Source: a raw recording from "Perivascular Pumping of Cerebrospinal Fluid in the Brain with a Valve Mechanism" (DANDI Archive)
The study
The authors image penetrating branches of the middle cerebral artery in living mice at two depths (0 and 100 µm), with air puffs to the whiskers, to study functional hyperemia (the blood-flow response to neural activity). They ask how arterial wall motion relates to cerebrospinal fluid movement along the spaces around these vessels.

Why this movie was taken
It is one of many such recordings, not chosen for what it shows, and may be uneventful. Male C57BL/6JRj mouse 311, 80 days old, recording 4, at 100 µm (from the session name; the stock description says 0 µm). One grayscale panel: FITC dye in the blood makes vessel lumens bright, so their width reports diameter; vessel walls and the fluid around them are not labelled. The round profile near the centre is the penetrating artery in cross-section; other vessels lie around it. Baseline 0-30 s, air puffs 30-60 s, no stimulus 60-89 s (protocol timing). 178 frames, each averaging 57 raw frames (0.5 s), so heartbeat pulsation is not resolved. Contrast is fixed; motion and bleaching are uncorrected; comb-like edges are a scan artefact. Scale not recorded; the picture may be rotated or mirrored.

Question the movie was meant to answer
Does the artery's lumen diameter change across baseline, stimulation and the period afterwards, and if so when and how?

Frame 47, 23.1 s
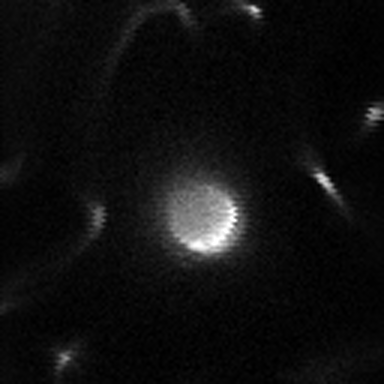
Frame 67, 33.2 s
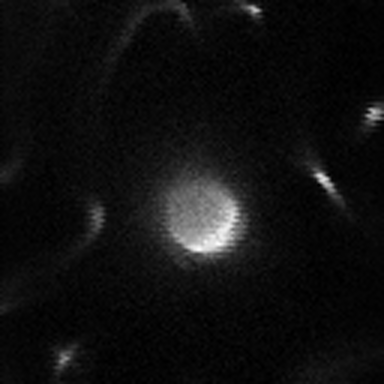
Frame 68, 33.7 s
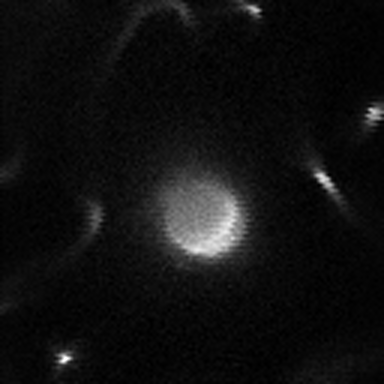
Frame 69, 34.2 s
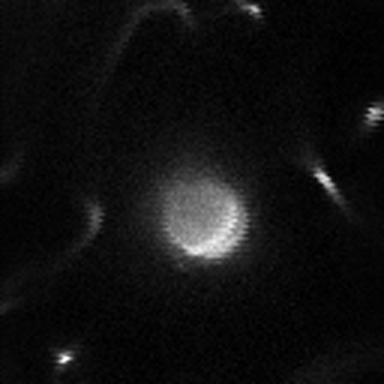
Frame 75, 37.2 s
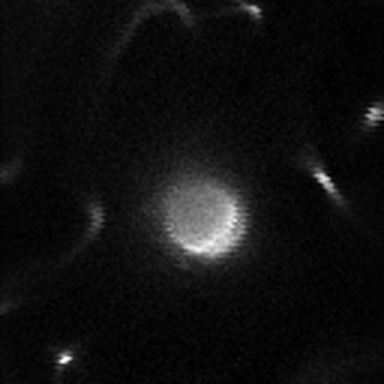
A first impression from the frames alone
A capillary dims for about 16 s and recovers in half a second as the artery first dilates. The frames show this vessel change from a compact bright spot to a dim, diffuse, slightly elongated one at about 17 s. It stays so until 33.2 s and is fully bright at 33.7 s, the interval of the steepest first widening. Dimming began as the small baseline widening of the artery ended, so both switches lie near changes in arterial calibre. It did not dim again when the artery later returned to rest, so the vessel behaves like a two-state switch and not a simple follower of calibre. Red cells exclude the dye and brief capillary stalls are known in mouse cortex. A stall or dense red-cell train released by a rise in upstream pressure or flow is inference. A white cell plug would look the same. A local depth shift of a bending vessel remains possible, because the profile also changes shape and some neighbours changed slightly.

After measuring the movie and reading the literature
A capillary stays dim until its artery widens
In one recording from a living mouse brain, one of six small vessels lost about half its dye signal at one spot for 16 seconds, probably because a blood cell lodged there, and brightened again just as the nearby artery began to widen; whether the widening freed it is untested.

What could not be shown comes first. This is one event in one of six small vessels. Raw frames that would show whether cells stopped moving are not available, and the other five movies contain no second case of the full sequence.

The observation itself is confirmed. A capillary far from the penetrating artery loses about half its core light at 17 s, deepens slowly, recovers in a single frame at 33.7 s and stays bright. The step is 14 standard deviations of the later bright state. Only the innermost few pixels dim; the arms where the vessel leaves the focal plane keep their light or gain slightly. No other vessel in the movie makes a sustained step. Bleaching, splicing, frame averaging or clipping cannot produce this, though averaging blurs the timing to 0.5 s and hides single cells.

A lodged blood cell explains the pattern best. Adding a small dark spot to the bright image leaves 4.0% of the dim image unexplained, against 7.7% for blur with shift and gain. That prefers an object over a focal shift without excluding the shift, and the elongated profile and tissue motion at release count on the other side. Core brightness does vary slightly with artery size, but far too little and in the wrong direction.

A complete stall is less certain. Flicker in the vessel's arms fell during the dim period, but 8.7% of other windows were as quiet, the core's flicker did not fall, and two neighbours were quieter too. Red and white cells cannot be distinguished.

Release by the artery is untested. Recovery falls in the steepest frame of the first dilation, measured with a fixed threshold; a rim-based threshold does not show that dilation clearly. About 8% of random release times would lie as close to one of the three dilations. The same capillary in a repeat recording never switched; its flicker stopped while the artery was wide. Across the five other movies, 10 of 37 vessels made 19 sustained steps; in the first 6 s of puffs three were down and none up. These are not proven stalls, but they give no support to a rule. The proposed link between dimming and a baseline narrowing is weak, and 'two-state switch' overstates a state that deepened gradually.

The kind of event is known. Giblin and colleagues report capillary stalls in mouse cortex whose prevalence falls around arterial dilations; a later paper cites a reduction of stalls by whisker stimulation in work that could not be opened. The dataset record does not mention capillaries, and the project's paper was not found. What remains new is the timing of one event.

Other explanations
(1) Local focal shift or bending, about 15%. For: the profile elongates, faint gains at both ends, release coincides with tissue motion, blur plus gain fits fairly well (7.7% unexplained), core brightness falls slightly with artery size in the later bright state (r=-0.40; r=0.11 before), so the vessel may move a little. Against: that slope, -0.058 per display px, is far too small for a 4.5-unit loss and has the wrong sign for brightening at dilation; no neighbour motion at onset; later dilations do not switch it; the blur fit still needs a 29% loss of light. (2) Continued flow with denser red cells, about 7%. For: core flicker did not drop. Against: arms not dimmed. (3) Bright is a plasma-only stall and dim is red-cell flow, about 3%. For: bright core exceeds the artery's centre; a quiet bright state of this capillary exists in rec_16006591. Against: here the bright state flickers well above that floor (ring median 0.0056 against about 0.0014). (4) Bleaching, global focus, saturation, splice, frame averaging or excerpting: cannot make one of six vessels step down and back. Only about 8 of 225 display pixels clip when bright, which would hide, not create, a drop. Averaging 57 raw frames does blur the switch times to 0.5 s and hides individual cells.

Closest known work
PMC10495839 (Giblin 2023, opened) is nearest: two-photon imaging of capillary stalls in mouse cortex, most individual stalls <8 s; section 2.4 'Arterial Dilations Transiently Reduce Stalls': prevalence fell by peak dilation, the decline starting before the peak (65 dilations, 9 regions). Same: a natural obstruction ending around an arterial dilation. Different: population average at 0.57 Hz; here one capillary at 0.5 s per frame during air puffs. What is left as new is only the timing of one event. PMC9204343 (opened): neural activity promotes recanalisation of microsphere-plugged capillaries; cites Erdener 2019 for whisker stimulation reducing stalling in healthy mice. PMC6501506 (Erdener 2019): could not be opened. PMC12340613 (opened): stalls lower local oxygen; no timing to dilation in the passages returned.

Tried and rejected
A first noise calibration from the artery suggested the spot was at the shot-noise limit in all states, which would have meant a cell-free vessel. Rejected: the same capillary in rec_16006591 has a much lower floor. Clipping was checked; it lowers core noise in the quiet bright state, so the floor is approximate. A general rule of release at dilation was tested and not supported: 0 up and 3 down among sustained steps in the first 6 s of puffs in five movies; rec_16006591 goes quiet during dilation; a vessel in rec_16006560 dims at about 34 s. The automatic dilation timing in a check uses the weak rim-based threshold and was not used. A focus change was tested by image fitting: less good than a local dark spot, not excluded.

